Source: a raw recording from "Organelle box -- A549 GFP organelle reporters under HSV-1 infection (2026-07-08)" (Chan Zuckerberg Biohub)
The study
Live A549 human lung adenocarcinoma cells, each well carrying one GFP-tagged organelle marker, are left uninfected or given mCherry-tagged herpes simplex virus 1 (HSV-1) at MOI 3 and imaged on a spinning-disk confocal.

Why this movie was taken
It is one of 32 infected fields (wells B2, C2) with the TOMM20 marker; 18 uninfected fields (wells A2, D2) are the control. The collection allows organelles to be compared with and without virus; this field was not chosen for what it shows. Top left: GFP-TOMM20 (mitochondrial outer membrane), a maximum projection that may not span the whole cell depth. Top right: label-free phase reconstructed from brightfield, one plane. Bottom left: viral mCherry, which fills infected cells, one plane. Bottom right: Hoechst (DNA), one plane. Seven frames, at 0, 3, 6, 9, 12, 15 and 18 h after virus was added; 0.351 µm per pixel. Contrast is fixed, gamma 0.7; the brightest parts can saturate. Bleaching, drift and focus are uncorrected. Cells can move, divide or detach unseen between frames, and fields of one well may overlap.

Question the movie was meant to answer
Do mitochondria, cell shape, nuclei and viral mCherry signal change over 18 h after HSV-1 is added, and if so when and in which cells?

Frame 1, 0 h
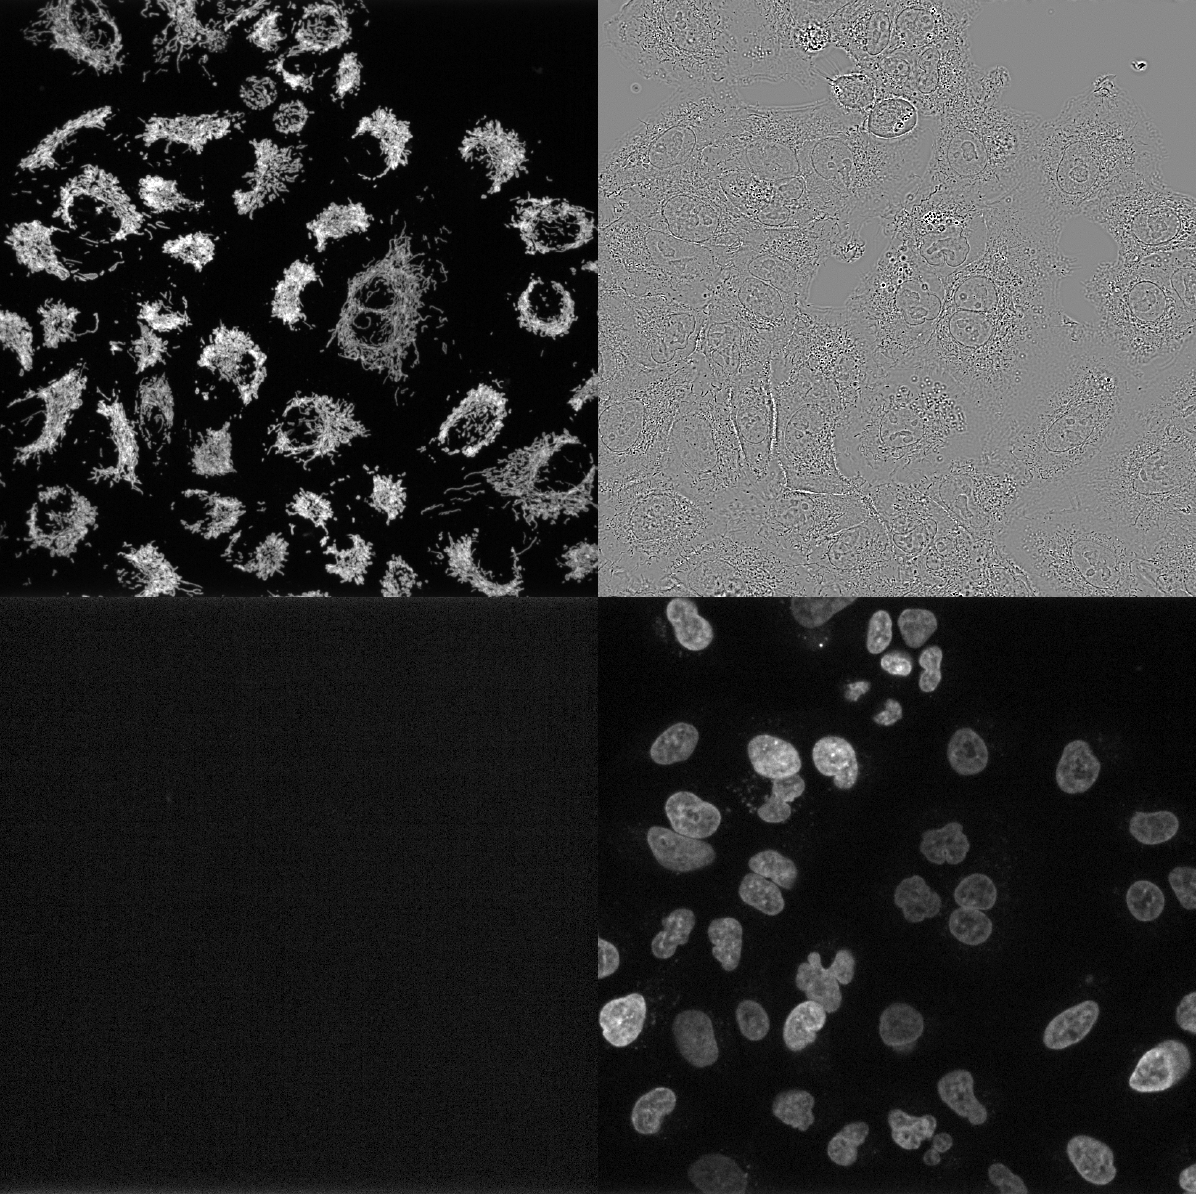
A549 lung epithelial cells keep their mitochondria as a network that microtubule motors spread through the cytoplasm and that fission and fusion remodel. GFP-TOMM20 marks the outer membrane of that network, where most imported mitochondrial proteins enter. From other work, HSV-1 fuses with the cell, its capsid travels along microtubules to a nuclear pore, and the genome is transcribed and copied in the nucleus, pushing host chromatin aside; mitochondria often gather near the nucleus later. The experiment asks whether these organelles change as viral mCherry accumulates, and whether every cell follows the same course.

At 0 h the cells show no detectable viral expression: mCherry is at background, as expected before new viral protein is made, so who is infected cannot yet be told. Most cells are flat and spread, with visible nucleoli and textured chromatin. Their mitochondria already differ: many form dense caps on one side of the nucleus or rings around it, while a few broad cells hold long filaments, including one network enclosing two adjoining nuclei, probably a binucleate cell. Perinuclear clustering alone therefore cannot signal infection here. Several nuclei are already lobed, and two rounded cells have small, compact nuclei, perhaps recently divided daughters or dying cells; this baseline variety predates any viral effect.

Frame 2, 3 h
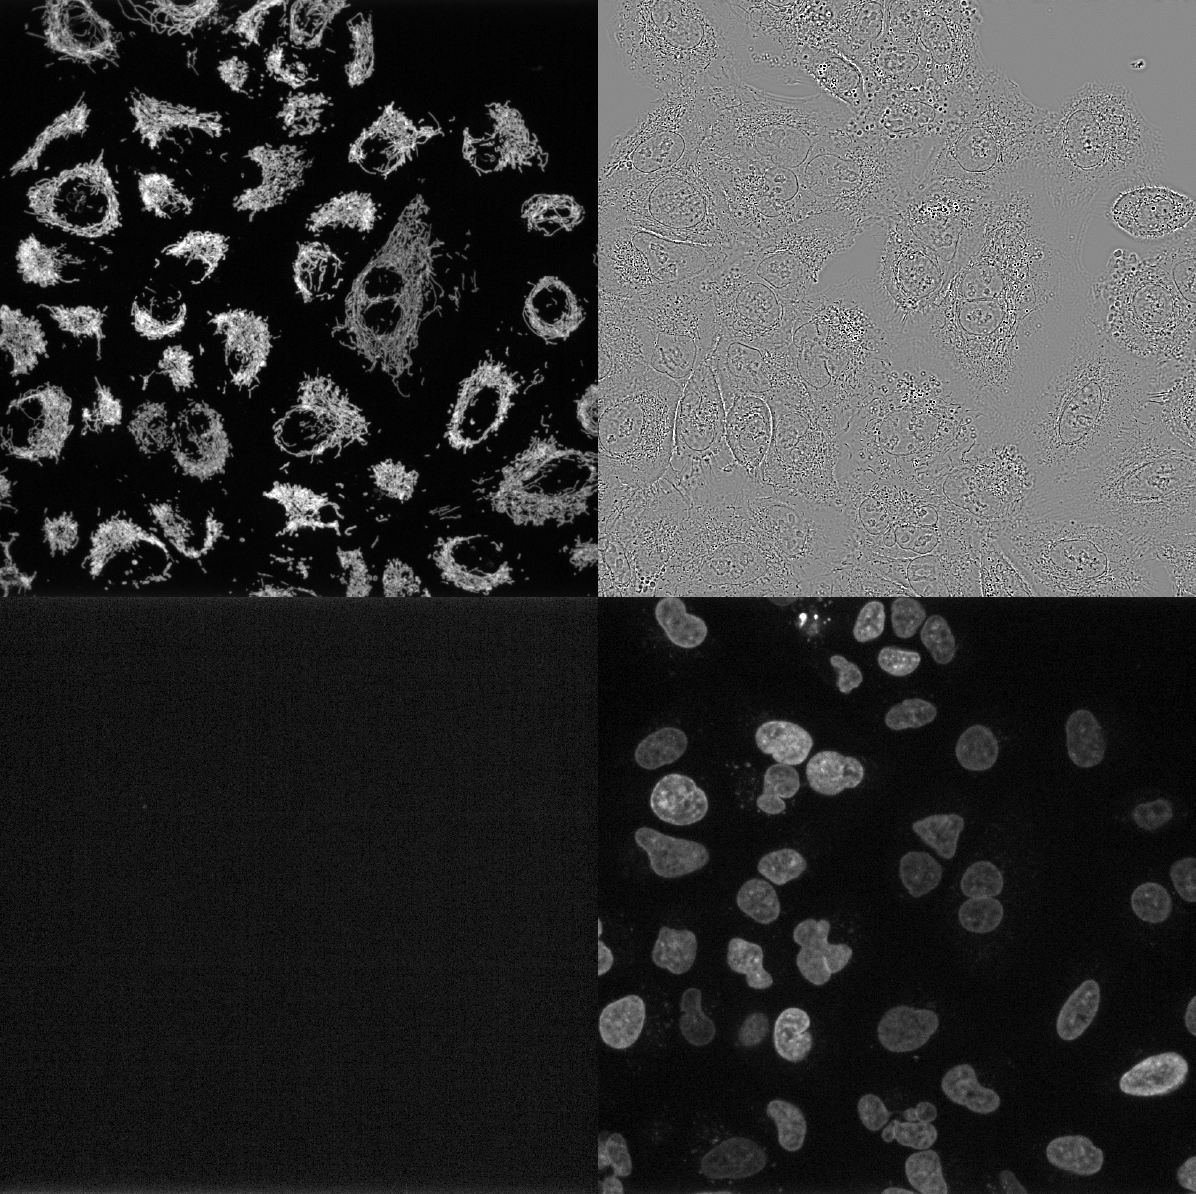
The cells still make no detectable viral mCherry at 3 h, so infected cells cannot yet be picked out. If entry has occurred, the virus is probably still delivering genomes or making too little mature mCherry to see.

Meanwhile the cells keep moving and reshaping. The two rounded cells with compact nuclei have flattened and their nuclei have enlarged, which favours recent daughters respreading after mitosis over the dying cells I had also considered. The adjoining nuclei remain inside one shared mitochondrial network, now drawn out toward one end, strengthening the binucleate reading.

Mitochondria in several cells now form longer, more distinct threads around the nucleus, perhaps through more fusion or spreading along microtubules. Some uninfected cells sharpen into threads over the same three hours, so recovery from handling or normal remodelling can explain this without virus, although an early viral contribution is not excluded. One cell at the edge of a gap has rounded up, with compacted mitochondria and a smaller, dimmer nuclear section: possibly entering mitosis, or retracting under stress.

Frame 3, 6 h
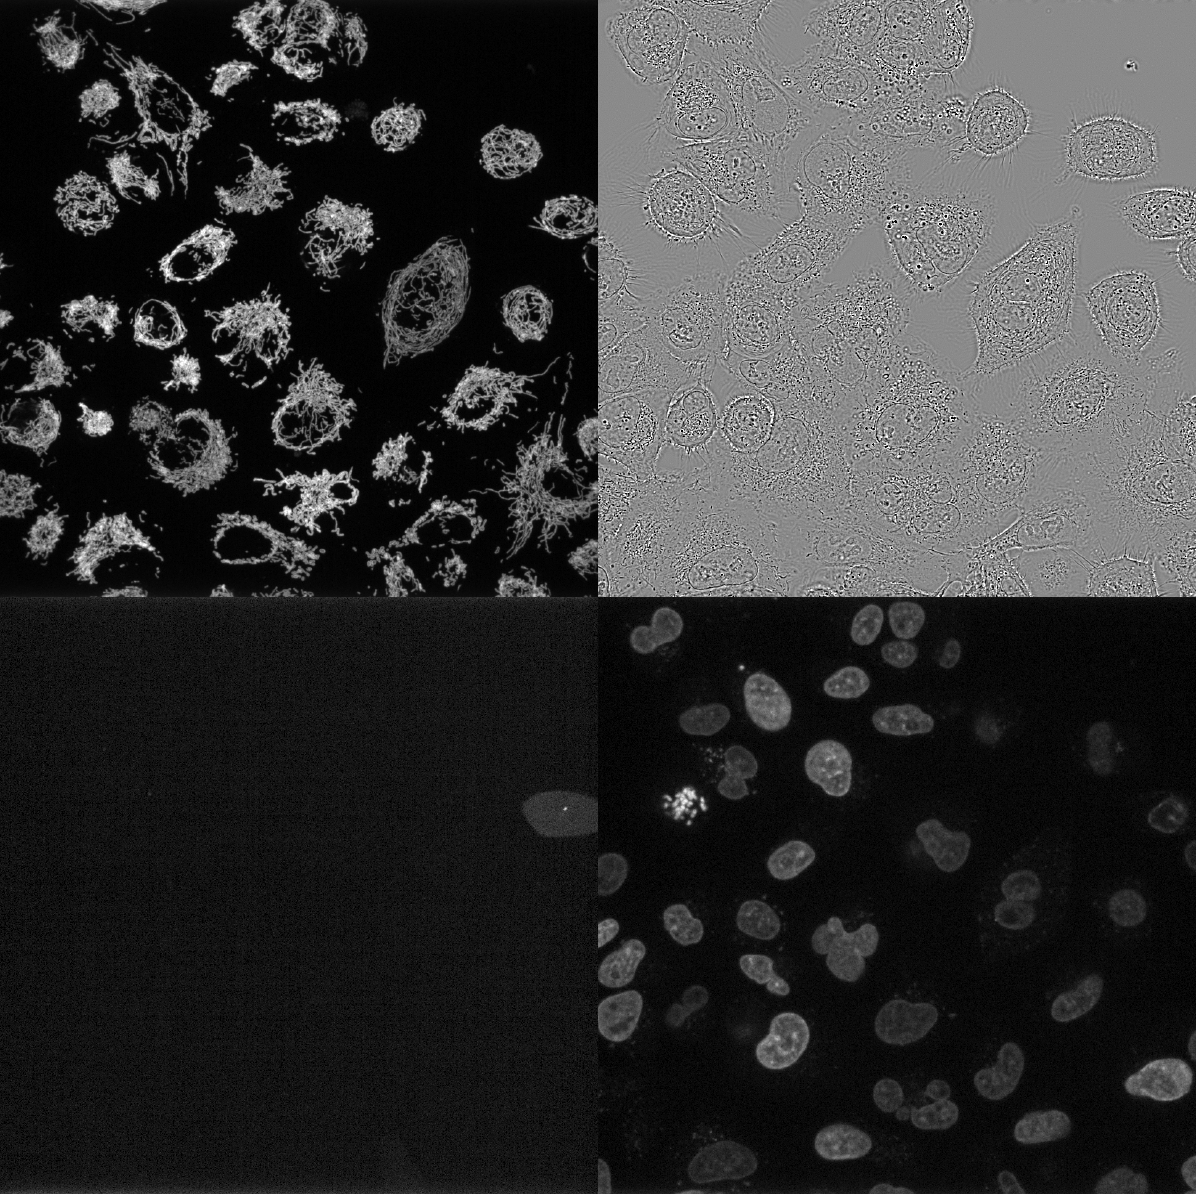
The first viral expression is now detectable, in two cells: diffuse mCherry fills the cell that had rounded beside the gap by 3 h, and a second cell at the lower border of the field is only just above background, at roughly an eighth of that level. The brighter one remains retracted, with a single nucleus that is dim inside with a brighter edge. This makes my earlier mitosis guess unlikely and favours retraction during infection. HSV-1 may be displacing its chromatin, although one focal plane cannot show that securely.

Several mCherry-negative cells near the gap have also retracted. They leave fine retraction fibres or sharp margins, while their mitochondria curl into compact baskets of threads. The binucleate cell has drawn in too, with its long mitochondria wrapping both nuclei. Uninfected fields spread over these hours instead of retracting, so weakened adhesion or cytoskeletal change before visible mCherry is the likelier reading, though local stress could still act here. Their dim nuclei may simply sit higher, out of the Hoechst plane.

Another rounded cell has condensed, scattered chromosomes ringed by thread-like mitochondria, most likely prometaphase, so not all rounding here is viral.

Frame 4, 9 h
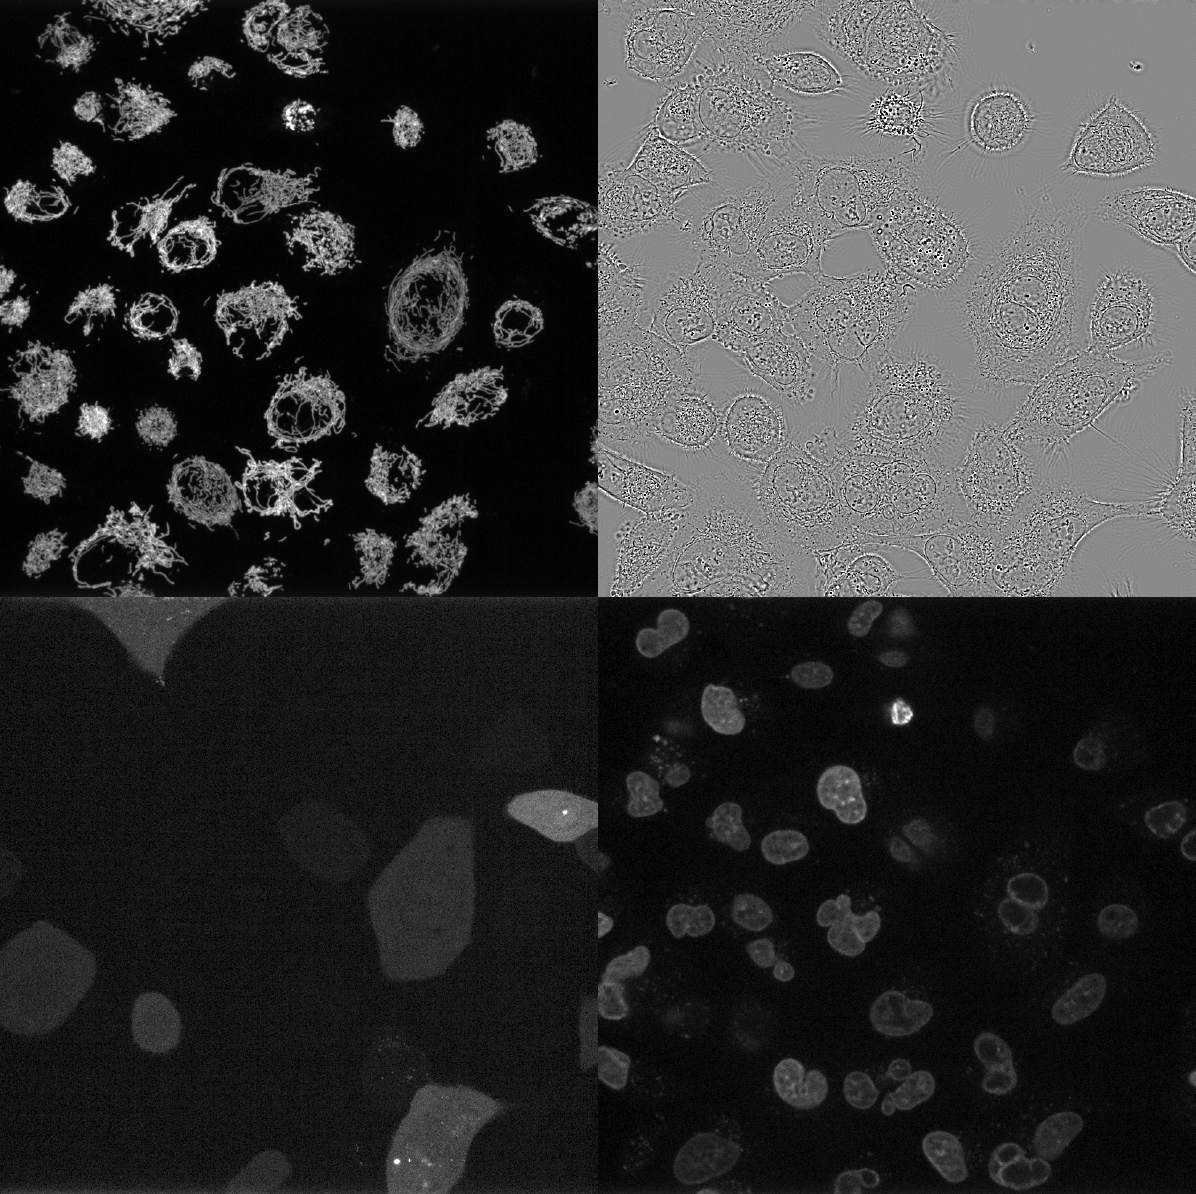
More cells now express viral genes, but out of step: mCherry is detectable in about thirteen cells and more than tripled in the first one. Expression probably starts at different times with genome dose and cell state; at MOI 3 many negative cells may simply be late.

The binucleate cell has become mCherry-positive, and both nuclei have changed from textured to dim with bright rims. These sharp rims make my out-of-plane explanation less likely here and fit chromatin pushed outward by viral replication. Remodelling can run ahead of the reporter: a two-lobed nucleus is already rimmed in a cell with very faint mCherry and a few puncta, and another nucleus has a dark hollow while its cell's mCherry is at the limit of detection. A small round cell, negative at 6 h, is now positive too, so rounding can precede visible mCherry. Yet other positive cells stay spread, and one round cell remains negative.

Mitochondria do not sort by mCherry: the binucleate cell keeps long, wrapped filaments, while negative cells also form rings and baskets.

The prometaphase figure has gone, and two irregular, textured nuclei now lie nearby, probably its daughters. One mCherry-negative cell, probably one of the two that had respread by 3 h, has collapsed, with condensed DNA and mitochondria clumped into bright blobs. It is probably dying; whether virus caused it is unclear.

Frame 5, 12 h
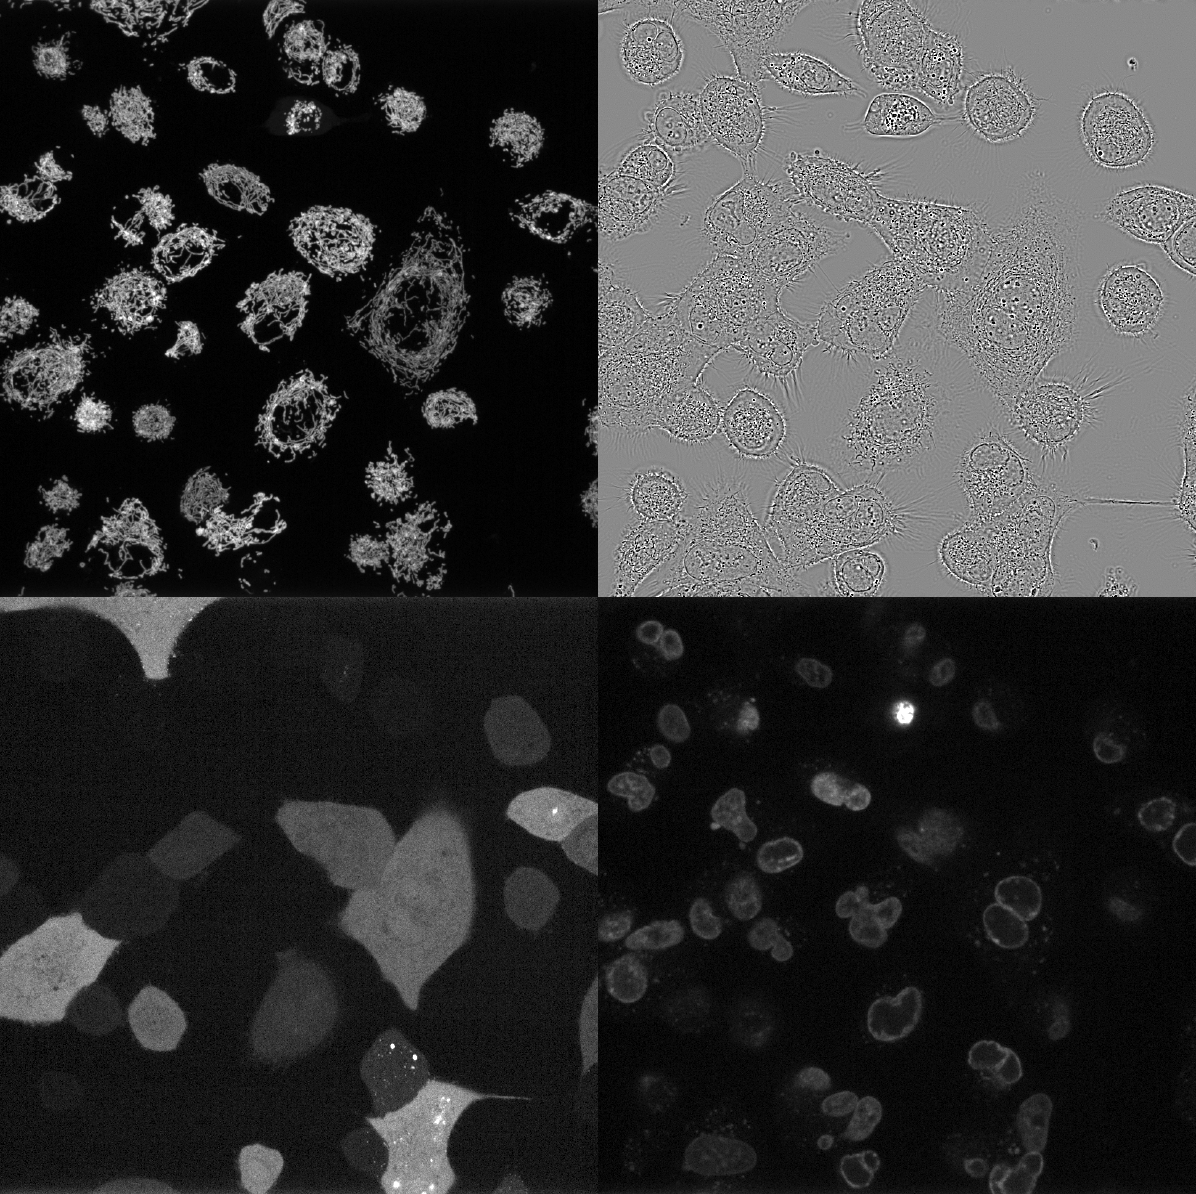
The infection is now gaining ground: viral expression rises steeply in cells that started early, such as the binucleate cell (more than three-fold) and its nearest spread neighbour, and begins in others, so nearly thirty cells carry mCherry. MOI 3 can explain late starters without spread; new virions from the earliest cells could contribute, but the frames cannot separate these.

Nuclear remodelling now tracks expression better than mitochondria do. The binucleate cell's two nuclei have swollen by over a third in section into larger rings with thin rims, fitting growing replication compartments that press chromatin outward. The two cells whose nuclei were already hollowing at 9 h with little or no mCherry now combine clear but modest mCherry with sharply rimmed, dark-centred nuclei, so this change begins before or with detectable expression. A negative cell's lobed nucleus stays textured.

Shape and mitochondria still diverge. Two newly or barely positive cells have rounded, one replacing its mitochondrial ring with a clump of short pieces, yet the binucleate cell spreads and keeps filaments. An mCherry-negative neighbour also retracts. The dying cell now has very bright compact DNA and diffuse GFP, supporting death without visible viral expression.

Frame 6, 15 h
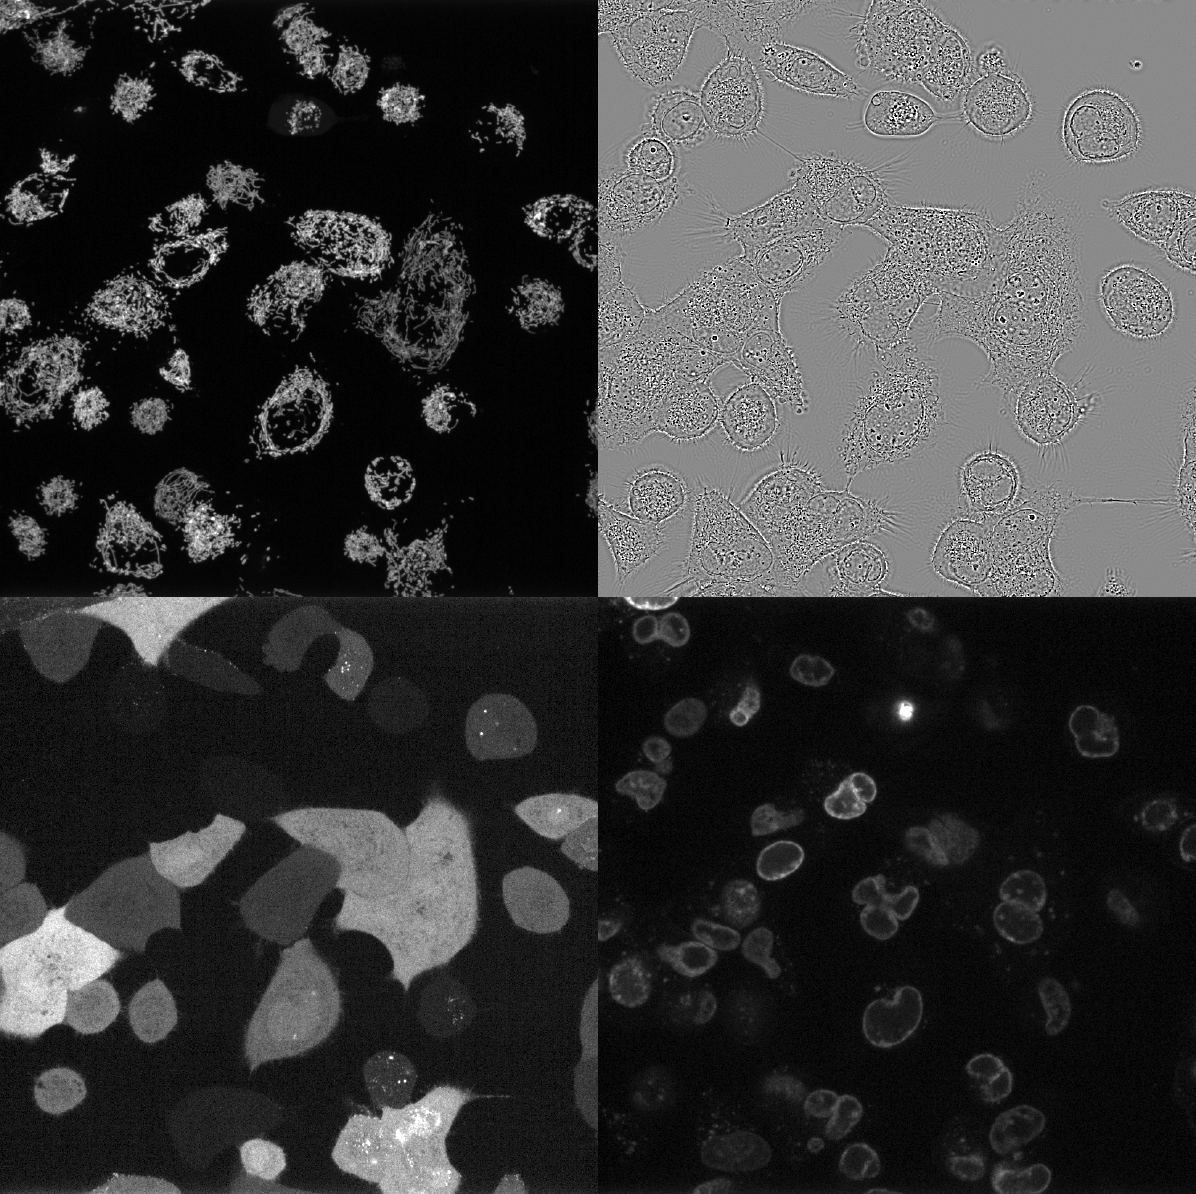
Viral expression is becoming the rule: about thirty-five cells now carry mCherry, most early starters keep brightening, and new cells begin faintly. Whether these are slow first infections or spread remains unresolved.

Nuclear remodelling can now be followed within individual cells. The lobed nucleus that stayed textured in a negative cell at 12 h has gained rims as its cell turns faintly positive, at only about 4% of the binucleate cell's signal. Another lobed nucleus is rimmed while its mCherry is still weak, so chromatin is probably displaced around or before the time the reporter becomes visible.

Mitochondria follow more often than before. A newly positive cell has exchanged long threads for a clump of short pieces, and a weakly positive cell has rounded with scattered fragments around its nucleus, suggesting more fission or less fusion. Yet the brighter binucleate cell keeps long filaments, so fragmentation does not scale with expression. The brightest spread cell near the lower edge, which already held a few mCherry puncta at 9 h, now holds many, possibly accumulating viral protein, and has shorter mitochondria. The first expresser is the exception to the brightening: it has barely changed since 12 h, so its reporter may have reached a plateau.

